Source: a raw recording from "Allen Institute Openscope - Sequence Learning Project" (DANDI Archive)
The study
Head-fixed mice on a running wheel passively watch three 2 s natural movie clips (A, B, C) while two-photon microscopy images four visual cortical areas at two depths each. Random-order sessions come before and after training on the fixed sequence A-B-C. It asks whether cortical neurons come to predict a learned sequence, and whether this is common to several areas.

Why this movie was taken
It is one excerpt of many, not chosen for content: a random-order session (clips and grey screen) with 3 earlier training sessions on record, 60 min in. Awake male mouse 680787, 110 days old, Cux2-CreERT2;Camk2a-tTA;Ai93(TITL-GCaMP6f); anteromedial visual cortex (AM), 163 µm deep. GCaMP6f in upper-layer excitatory neurons brightens when a cell fires. Left: fluorescence. Right: same field as dF/F against each pixel's median in this clip, 0% black to 89% white; flicker speckle is noise. 142 frames over 59.26 s, about 0.42 s apart, each averaging 4 raw frames; single plane, motion-corrected, smoothed; 1.2 µm per pixel. Onsets (s): A 6.8, 14.9, 26.9, 32.9, 36.9, 42.9, 46.9, 58.9; B 8.8, 24.9, 44.9, 50.9, 52.9, 54.9, 56.9; C 0.8, 2.8, 4.8, 16.9, 30.9, 34.9, 38.9; grey -1.2, 10.8, 12.8, 18.9, 20.9, 22.9, 28.9, 40.9, 48.9. The mouse runs throughout (3 s means 23-66 cm/s).

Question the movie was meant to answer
Which cells, if any, change brightness, when, and is there any relation to the clips, grey screen or running?

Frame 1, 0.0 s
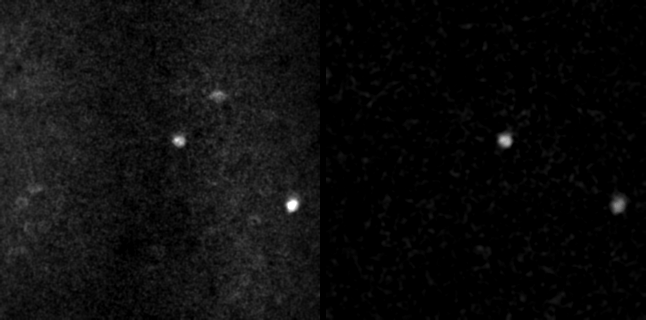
These are excitatory neurons in upper layer 2/3 of anteromedial visual cortex, a higher visual area. They integrate input from primary visual cortex with local recurrent, thalamic and feedback signals, including signals tied to running. Spikes open voltage-gated calcium channels, and GCaMP6f in the cytosol binds the incoming calcium and brightens within tens to hundreds of milliseconds, then fades over roughly a second or less after brief firing. In upper layers, firing is usually sparse. The experiment asks whether these cells follow particular clips, grey screen or running, and, after training on A-B-C, whether they carry any trace of prediction.

The network is now mostly quiet, with grey on screen for 1.2 s and clip C still 0.8 s away. Two somata, one near the centre and one toward the field's edge, stand well above their own medians in dF/F, so both have raised calcium. The edge cell is brighter in raw fluorescence but has the smaller dF/F, implying a higher baseline. A third soma, above the central one, is visible only in raw fluorescence, so it sits near its median, as do the faint ring-like cells whose nuclei exclude the indicator. Both active cells may be firing during grey or still clearing calcium from before it; one frame cannot separate these, or a link to running.

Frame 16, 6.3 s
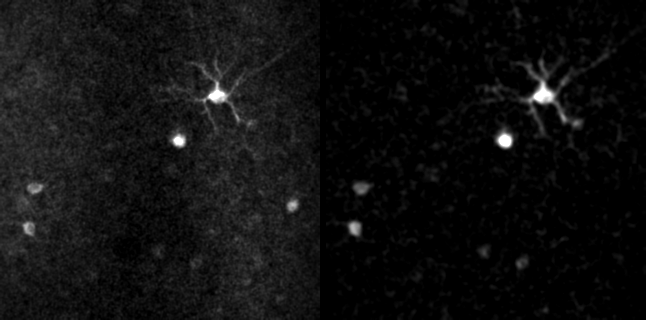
The network has shifted from near quiet to sparse, asynchronous firing during three consecutive showings of clip C. The central cell bursts first: its soma and long branches fill with calcium together by 1.7 s, 0.9 s into the first C, probably because spikes propagate back into the branches. The soma declines through 5.0 s, including the whole second C, then soma and branches light again at 5.5 s, 0.7 s into the third C. That implies renewed firing rather than slow clearance, tied to two of the three Cs.

The cell above it stays near baseline through 5.9 s, then reaches strong calcium by 6.3 s, about 1.5 s into the third C, with its in-plane, probably basal, dendrites lit along with the soma. It was silent at similar points in the first two Cs (2.1 and 4.2 s), so C alone does not explain it.

The edge cell loses calcium by 1.3 s, fires again around 4.2-5.0 s, then falls. At the opposite edge, one larger cell peaks at 5.0 s, only 0.2 s into C, while its outer ring-shaped neighbour is intermittently active from 0.4 s, too early to be a response to C. Internal state or running could contribute; steady running alone does not explain such different timing.

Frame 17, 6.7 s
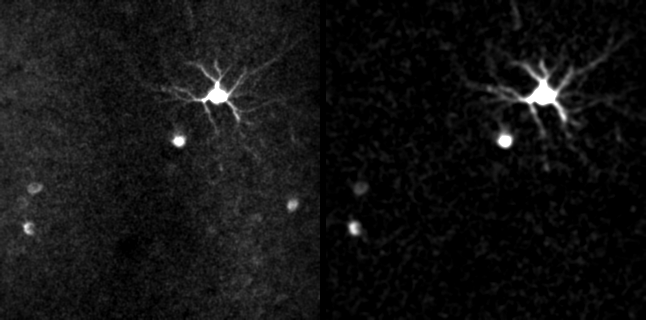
The multi-branched neuron is still firing, and its calcium is climbing faster than pumps and exchangers can clear it. Between 6.3 and 6.7 s its soma brightens further, its proximal dendrites roughly double in signal, and extra fine branches emerge on both sides, so the event involves much of the in-plane arbor rather than one branch. This favours a continuing burst with back-propagating spikes, although local dendritic spikes could contribute and 0.42 s sampling cannot show which compartment led. Signal fades outward, probably because thinner branches hold less indicator and may also receive weaker spikes. The rise began during the third C and this frame essentially precedes A at 6.8 s, so A did not trigger it.

This is not a network-wide surge: the central cell stays high, while the larger opposite-edge cell loses calcium and its outer ring-shaped neighbour holds. Two weakly active cells elsewhere and a small body beside a dendrite tip fade, consistent with brief firing ending, though these signals are faint.

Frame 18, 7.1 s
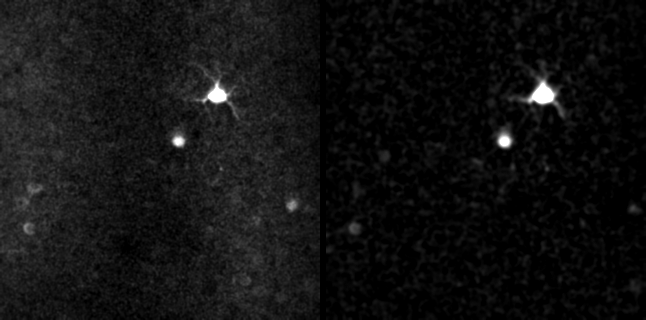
The multi-branched neuron's burst has probably slowed or stopped, and its dendrites are clearing calcium ahead of the soma. Within 0.42 s the fine outer branches drop to near baseline and the proximal stubs lose about three quarters of their signal, while the soma is still too bright on this scale to show any modest decline. Thin dendrites have more membrane per volume, so pumps and exchangers probably empty them faster, and the soma's larger calcium load lingers. The other cells keep their sharpness and position, so a shift of the tissue is unlikely to explain the loss.

The larger opposite-edge cell and its outer ring-shaped neighbour also lose calcium: the first is nearly at baseline and the second is much weaker, as expected when firing ends. The central cell remains high, so the decline is not shared by every active cell.

Clip A began only about 0.3 s ago, and no cell clearly brightens. The decay coincides with the C-to-A switch, but one transition cannot show that the switch ended the burst.

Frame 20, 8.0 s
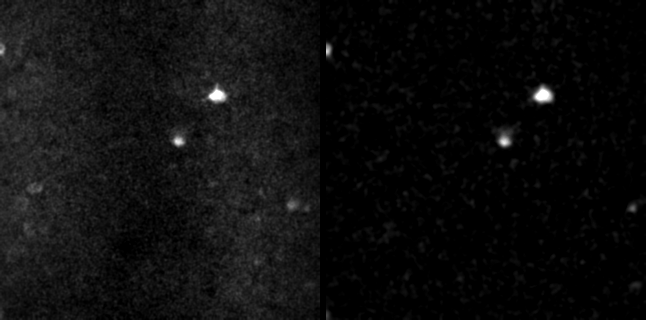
The burst in the multi-branched neuron has very probably ended, and its soma is now clearing calcium too. The fine dendrites drop out by 7.6 s and the proximal stubs nearly vanish by 8.0 s, while the bright somatic area shrinks. This dendrite-before-soma order supports faster extrusion from thin branches, with slow unbinding from GCaMP6f extending the tail.

The central cell, still high at 7.1 s, now declines steadily, so it has slowed or stopped firing under A. A faint patch just above it fades less, perhaps its own process or a slightly out-of-plane neighbour. The remaining active cell at the opposite edge returns to near baseline.

A small cell beside the bright edge neuron rises modestly at 7.6 s, then eases. One cell at the field's margin lights up at 7.6 s and is dark by 8.0 s, when another appears; the field stays registered to within a micron, so these are probably brief bouts of firing. By 1.2 s into A, there is no broad response; most of what is visible is decay of activity begun under C.

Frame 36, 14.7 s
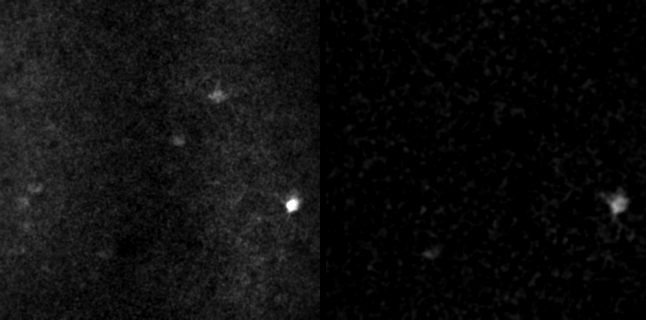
The bright edge neuron now dominates, firing in repeated bouts while the network around it quiets. Its somatic signal has already nearly tripled in the frame that spans B onset at 8.8 s, and it peaks at 9.2 s with several dendrites lit, probably by back-propagating spikes. A rise this early leaves B almost no time to drive it. The branches fade by 10.1 s while the soma stays high, and dF/F nears zero by 11.3 s. Its calcium rises again by 12.6 s, eases by 13.9 s and returns by 14.7 s, all under grey. Such renewed rises without a clip favour recurrent input or internal state.

At 11.3 s its soma is brighter in raw fluorescence than at 8.0 s despite near-zero dF/F, so the "higher baseline" inferred earlier may partly reflect frequent firing that raises its median.

The multi-branched and central cells finish clearing calcium by about 12 s. A cell at the field's margin is active from 8.4 to 9.2 s, across the A-to-B switch. The outer ring-shaped cell at the opposite edge starts to rise at 10.5 s, while B is still on, is strongly active at 10.9-11.3 s and mostly quiet by 12.6 s. Its early start argues against a simple response to clip offset.

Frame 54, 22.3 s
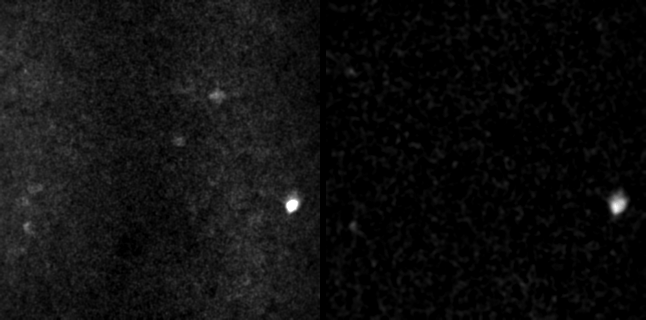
The bright edge neuron keeps firing in separate bouts, clearing its calcium between them. It is near its median at 16.0 s, rises from 16.4 s and peaks at 16.8 s, all within A, so the C that starts at 16.9 s does not cause this bout. It is near median again by 18.5 s and falls below it by 19.8 s, in grey. It then makes a small bout at 20.6 s and a large one that starts at 21.4 s and stays high through 22.3 s, the later frames 2.5-3.4 s into continuous grey. No fresh clip is needed, so recurrent drive or internal state is more likely.

Other cells take brief turns. A small cell beside the edge neuron is active at 18.1-18.5 s, and a roughly triangular, probably pyramidal neuron rises from 18.1 s and peaks at 18.9 s, late in C and into the switch to grey. Both are quiet by 19.8 s, and the network is then nearly silent.

At 21.0 s the outer ring-shaped cell at the opposite edge is strongly active, and it has mostly cleared by 22.3 s. It fires about 2 s after C ended, with no change on screen, so a prompt offset response is unlikely. Running continues throughout and cannot alone explain these differing times.

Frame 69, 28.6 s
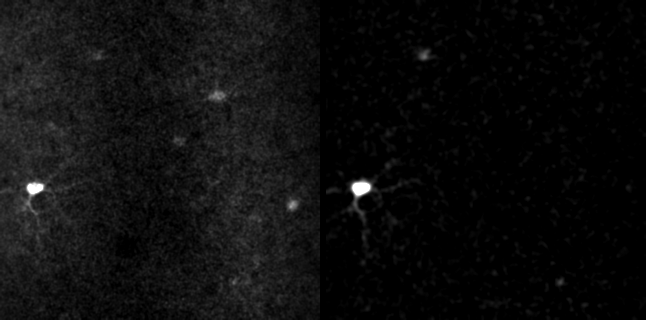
The larger neuron at the edge opposite the bright one has fired a strong burst late in A. It is near baseline at 28.2 s, but by 28.6 s (1.7 s into A) its soma is intensely bright and several dendrites are lit, probably by back-propagating spikes. It did not burst during the two earlier A showings and was strongly active at 5.0 s, just into a C, so a feature late in A may have contributed, but A alone does not reliably drive it.

The bright edge neuron clears its calcium to about its median by 24.0 s, begins rising at 24.4 s under grey, and peaks with branches lit in the frame that spans B onset at 24.9 s. It is already falling at 25.2 s, so B did not start this bout. The outer ring-shaped cell at the opposite edge, a cell between them and a small spot rise only at 25.2 s, 0.3 s into B, which fits an onset response better, though one showing leaves coincidence possible. By 27.7-28.6 s the edge neuron falls below its median, indicating reduced firing. Two other cells rise weakly at 27.7 s and fade by 28.6 s, so activity stays sparse.

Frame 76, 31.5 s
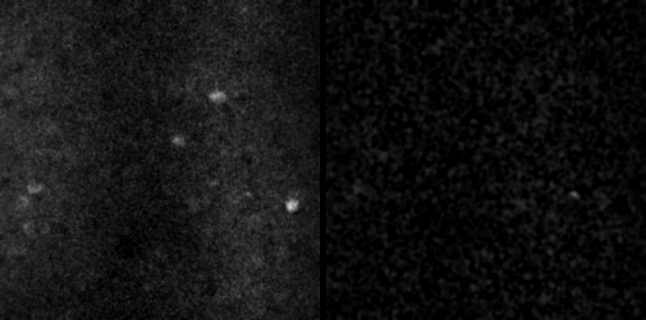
The neuron that burst late in A has stopped or sharply slowed its firing and is clearing its calcium. Its dendrites have lost their signal by 29.0 s, only 0.1 s after grey began, while its soma is still bright, repeating the dendrite-before-soma order of the multi-branched cell. The soma then falls steeply through 29.4 s, lingers at a low level through 30.7 s and is near median by 31.5 s. Such early dendritic loss suggests firing slowed around or just before the clip ended, so grey need not have stopped it. The slow tail could be residual clearance or a few extra spikes.

The outer ring-shaped cell and another cell become weakly active by 30.3 s, well into grey, and fade by 31.1-31.5 s, too late for a prompt offset response.

The bright edge neuron makes two small bouts, at 29.4 s, 0.5 s into grey, and at 31.5 s, 0.6 s into C. Each raises its raw fluorescence sharply, but dF/F stays dark because its frequent firing has raised its median. The central neuron also steps up slightly by 31.5 s, so the response to C is small and confined to a few cells.

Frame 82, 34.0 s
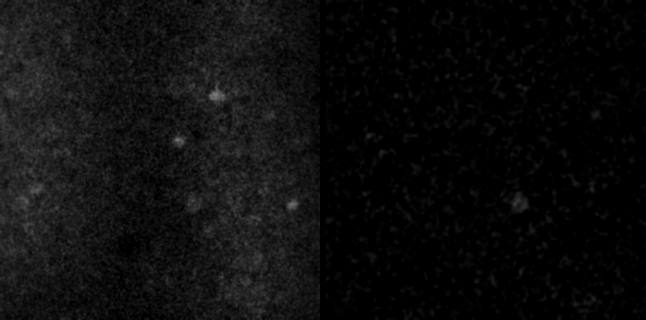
Brief firing passes between separate cells during C, with no network-wide response to the switch to A. By 31.9 s, 1.0 s into C, a compact soma beside the multi-branched neuron has jumped from baseline to strong calcium. It decays through 32.4 and 32.8 s and is near median by 33.2 s, as expected of a short burst followed by clearance.

A cell below the central one rises at 32.4 s, strengthens by 32.8 s and stays active at 33.2 s, so its firing began before A. It lies far from the triangular cell active late in C at 18.5 s, so two different neurons fired late in these two Cs rather than one repeating its response. Its signal drops by more than half at 33.6 s, much more than the field's dimming of about two per cent, so its firing has slowed.

A cell near the opposite edge, faintly active at 31.9 s, peaks at 33.2 s, 0.3 s into A, then falls. The bright edge neuron loses about half of its remaining signal between 31.9 and 34.0 s, so it has probably stayed largely silent through C and into A.

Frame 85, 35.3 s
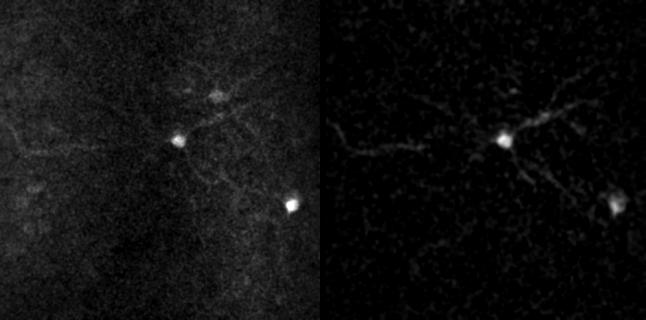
Three neurons fire in succession around the switch from A to C, each as a separate burst. The inner ring-shaped cell at the opposite edge jumps up by 34.5 s, 1.6 s into A, then weakens at 34.9 s and is near median by 35.3 s, so its burst was brief. Its outer neighbour stays quiet.

The bright edge neuron ends its quiet spell at 34.9 s with soma and dendrites lit together. This frame straddles C onset, leaving almost no time for a C-driven calcium rise, so recurrent or internal drive is more likely. Its branches fade by 35.3 s while the soma stays high, repeating the dendrite-before-soma order.

The central neuron goes from baseline to a strong burst by 35.3 s, 0.4 s into C, filling long dendrites probably through back-propagating spikes. It also surged 0.9 and 0.7 s into two earlier Cs, but not in those at 2.8 and 16.9 s, so C may favour it without reliably driving it. A distant process lights up with it across an unlit gap. The same process lit with the central neuron at 1.7 s and more faintly at 5.5 s, so it is probably one of its own branches that dips out of plane. The multi-branched soma does not join in.

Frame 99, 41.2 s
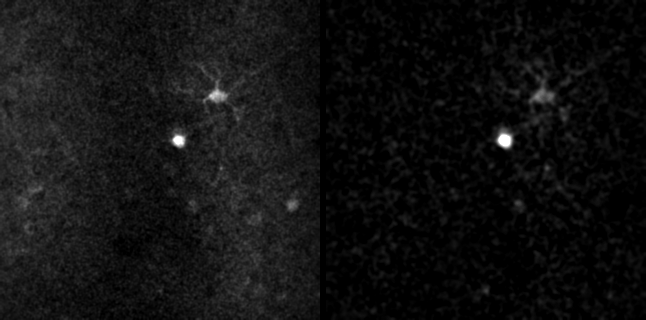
The central neuron has kept firing for about 6 s, across C, A, C and into grey, while its neighbours take only brief turns. Its calcium dips and is reloaded at least three times: at 37.0 s, in the frame that spans A onset, with its branches lit again; at 39.5 s, 0.6 s into C; and at 41.2 s, 0.3 s into grey. GCaMP6f decay alone could not hold it up this long. Reloading under three stimulus types argues for recurrent or internal drive over any one clip, although four of its surges so far have come 0.4-0.9 s into a C.

The bright edge neuron instead clears to near median by 37.4 s and dims further in raw fluorescence. One distant cell becomes active at 36.6 s, late in C, and is fading by 37.4 s, so A did not start it. Two small cells are lit at 37.4 s, 0.5 s into A, and two others take turns at 37.8-38.7 s, so no shared onset response is evident.

The multi-branched neuron, at baseline through 40.8 s, now fires again, its soma and dendrites lit together. This frame is 0.3 s into grey, so firing could have begun at the end of C or at its offset.

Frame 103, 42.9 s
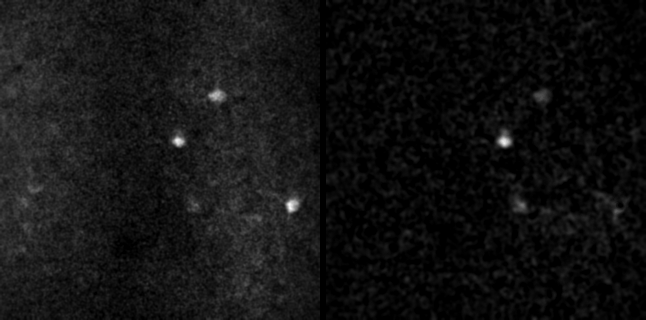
The multi-branched neuron fires a second burst, weaker than its first, and then clears it. By 41.6 s, 0.7 s into grey, its soma has more than doubled over its 41.2 s level and its branches are sharply lit, yet the dendritic signal reaches only about a third of the first burst's peak. At 41.2 s its branches had already reached about three quarters of this peak while its soma was below half, probably because thin dendrites also load calcium faster. The branches fade by 42.0 s, while the soma declines through 42.9 s. Much of the calcium therefore arrived after C ended, so a late-C or offset influence remains possible, though most C showings and most grey onsets did not drive it.

The central neuron loses calcium gradually under grey, as its long run of firing slows.

At 42.9 s the bright edge neuron abruptly fires again. Its soma jumps in raw fluorescence and its dendrites rise in dF/F, yet somatic dF/F stays dark, probably because frequent firing raised its median. A cell below the central one rises with it. A is only just starting, so recurrent or internal drive is likelier.

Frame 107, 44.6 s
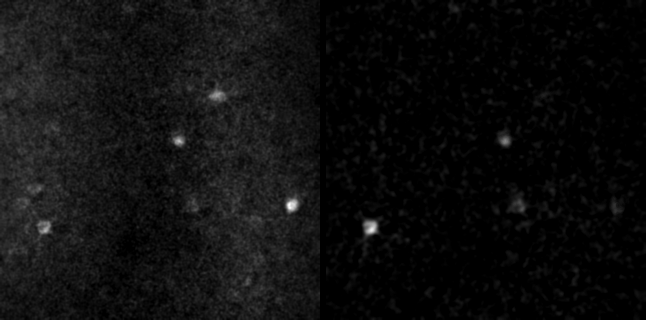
The inner ring-shaped neuron at the opposite edge fires a strong burst late in A. It brightens weakly at 43.3 s, returns to near median by 44.1 s, then jumps by 44.6 s, 1.7 s into the clip, with a faint process lit below it. The indicator fills its cytosol but not its nucleus, hence the ring. This is the same cell that fired 1.6 s into A at 34.5 s, so a late-A feature becomes a stronger candidate. The late-A burst at 28.6 s came from a larger neighbour, and several A showings drove neither cell.

The bright edge neuron fires in two bouts: its raw fluorescence falls through 43.7 s, then rebounds by 44.1 s, with dF/F rising around its soma. The cell below the central one fades, then rises weakly again at 44.6 s. The central and multi-branched neurons mainly clear calcium, so they have slowed or stopped firing. A cell at the field's margin peaks at 43.7 s and fades by 44.1 s, while the field itself stays in register.

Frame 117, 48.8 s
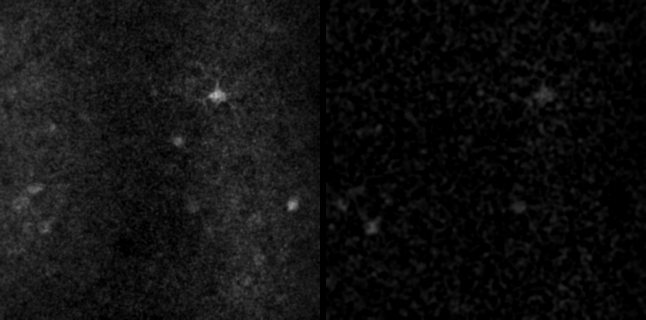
The bright edge neuron fires a strong burst just after B begins, then falls quiet. By 45.4 s, 0.5 s into B, its soma and branching dendrites are lit, probably by back-propagating spikes. The branches clear by 45.8 s, the soma is near median by 47.1 s, and it drops below median by 47.9 s. This burst follows B onset, but its rises around the two earlier Bs had begun by the onset frame or before it, so a B response is weakly supported.

The ring-shaped neuron and the central cell clear their calcium, and a compact soma beside the multi-branched neuron rises briefly at 46.7 s, late in B. The network is nearly silent at 47.5 s, 0.6 s into A, so A onset drives no broad response.

At 48.8 s, 1.9 s into A, the inner ring-shaped neuron rises again, more weakly than at 44.6 s, so it has now fired late in three A showings. The multi-branched soma and dendrites also brighten faintly around the switch to grey. The field keeps its focus, so this probably reflects firing rather than tissue movement.

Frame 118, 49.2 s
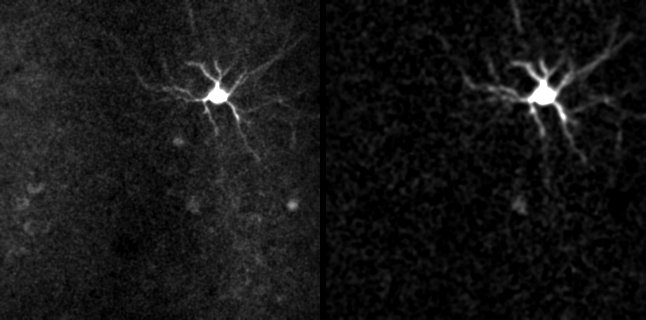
The multi-branched neuron fires its third burst, as strong as its first, loading calcium through much of its arbor within one 0.42 s step. Its faint soma of 48.8 s is now intensely bright, and every main dendrite lights up with it, some far from the soma. Such fast, simultaneous loading fits a burst of spikes propagating back into the dendrites, possibly with local dendritic spikes adding to it. Isolated distal segments are probably branches that dip out of plane, though another cell's process is possible.

This is 0.3 s into grey, the same delay as its 41.2 s rise after C, so an offset response gains support. The faint rise at 48.8 s may precede grey, however, and no such burst followed the clip-to-grey switches at 10.8, 18.9 and 28.9 s.

The network does not join in: the inner ring-shaped neuron falls back to near median, and only a weak cell below the central one stays up. The resting cells keep their places and outlines, so the fall of the ring-shaped neuron's signal reflects the end of a small bout.

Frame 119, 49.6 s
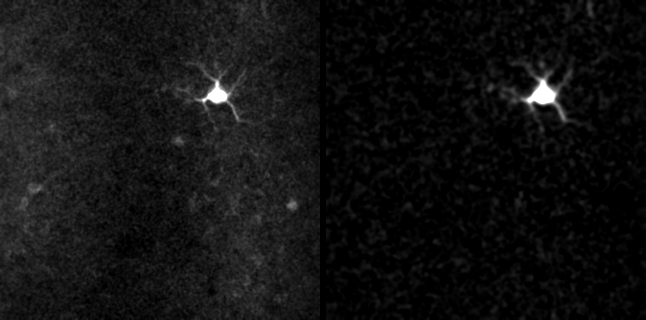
The multi-branched neuron has probably stopped or sharply slowed its firing, and its thin dendrites are clearing calcium while the soma still holds its load. Within 0.42 s the far branches lose over three quarters of their signal and the proximal dendrites about 60 per cent, the thickest stub staying strongest, repeating the dendrite-before-soma order of its earlier bursts. The soma is too bright on this scale to show whether it has begun to decline. Because the surrounding cells stay sharp and in place, this is clearance rather than the arbor slipping out of focus.

The offset idea gains little: 0.7 s into grey these dendrites are already emptying, whereas at the same delay after C (41.6 s) they were sharply lit. The two bursts therefore share a start near grey onset, but not a fixed time course.

The weak cell below the central one fades to near median and no other cell clearly rises, so grey evokes no broad response.

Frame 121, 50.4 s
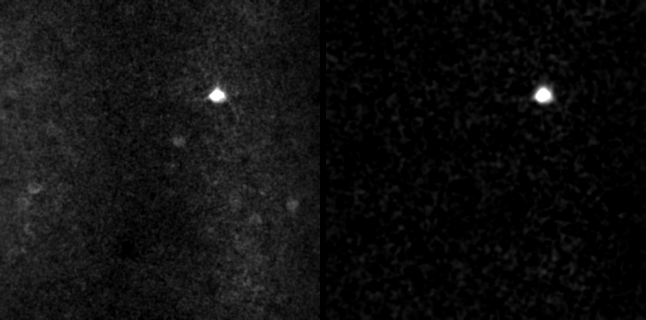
The multi-branched neuron's burst is very probably over, and calcium clearance has now reached its soma. Only a short upper stub and a faint side stub remain at 50.0 s. By 50.4 s both have gone and the bright somatic area has shrunk to a compact core, in raw fluorescence as well as dF/F. The dendrite-before-soma order thus follows this third burst through to the soma, where a large calcium load and slow unbinding from GCaMP6f probably keep the signal up. A thin distal process at the field's margin fades over the same interval, so it could be another branch of this neuron, though shared timing cannot prove it.

No other cell fires visibly. The bright edge neuron dims further in raw fluorescence and stays dark in dF/F, so it is probably silent. Near-silence 1.5 s into grey, while the mouse keeps running, argues again that running alone does not drive these cells. With B 0.5 s away, no cell shows anticipatory activity.

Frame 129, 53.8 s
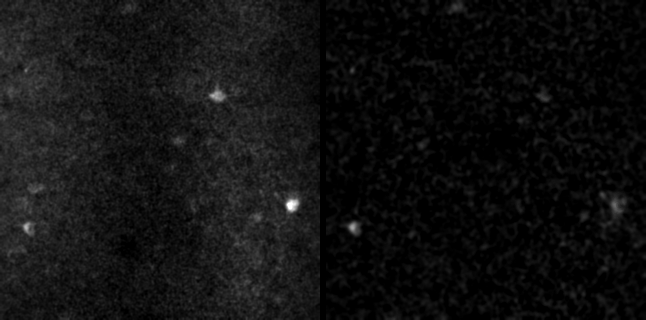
The inner ring-shaped neuron at the opposite edge fires its strongest burst of the recording early in B. Its signal is just rising at 50.9 s, in the frame that spans B onset, peaks at 51.3 s with a process lit, and fades by 52.1 s. A cell that had fired late in three A showings therefore also fires without A. Its outer neighbour takes a separate turn, strongly active at 53.4 s, 0.5 s into the second B, and about halved by 53.8 s. A cell at the field's margin rises at 51.3 and 53.0 s, close to both B onsets.

The bright edge neuron fires late, which weakens a B-onset response further. It stays dim through 51.3 s and is only slightly brighter at 51.7 s. By 52.1 s, 1.2 s into B, its soma jumps in raw fluorescence and its branching dendrites light up. The branches then fade while the soma stays bright, repeating the usual order. During the next B it is dimmer at 53.4 s, 0.5 s in, but brighter again by 53.8 s, implying renewed firing.

The multi-branched neuron clears most of its calcium over about 4 s but still sits above its median at 53.8 s, probably because its load was large, though a few extra spikes could prolong the tail.

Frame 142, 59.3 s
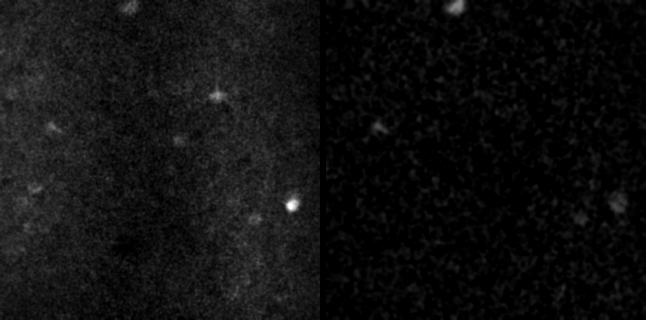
Repeated B gives the bright edge neuron no fixed drive. Its calcium eases by 55.1 s, climbs 0.6 s into the next B and peaks at 55.9 s with branches lit, yet it falls through the fourth consecutive B and is well below median at 58.4 s, 1.5 s in. It rises again at 58.8 s, in the frame that spans A onset, too early for A to be the cause.

The outer ring-shaped cell at the opposite edge is a better B candidate: after its burst at 53.4 s it rises weakly at 55.5 s and again at 57.2-57.6 s, early in each of three successive Bs. The first rise is strong and the next two are small and about equal, which could reflect adaptation, but the Bs at 44.9 and 50.9 s did not drive it. Its inner neighbour joins weakly at 55.1-55.5 s.

A margin cell peaks at 55.1 s, 0.2 s into B, stays quiet at the next B and brightens again at 58.8-59.3 s along with the edge neuron, perhaps through shared input. Other cells take single turns, and the central and multi-branched neurons do not burst. With running continuous, neither running nor clip identity alone explains this sparse firing; no predictive pattern is evident.

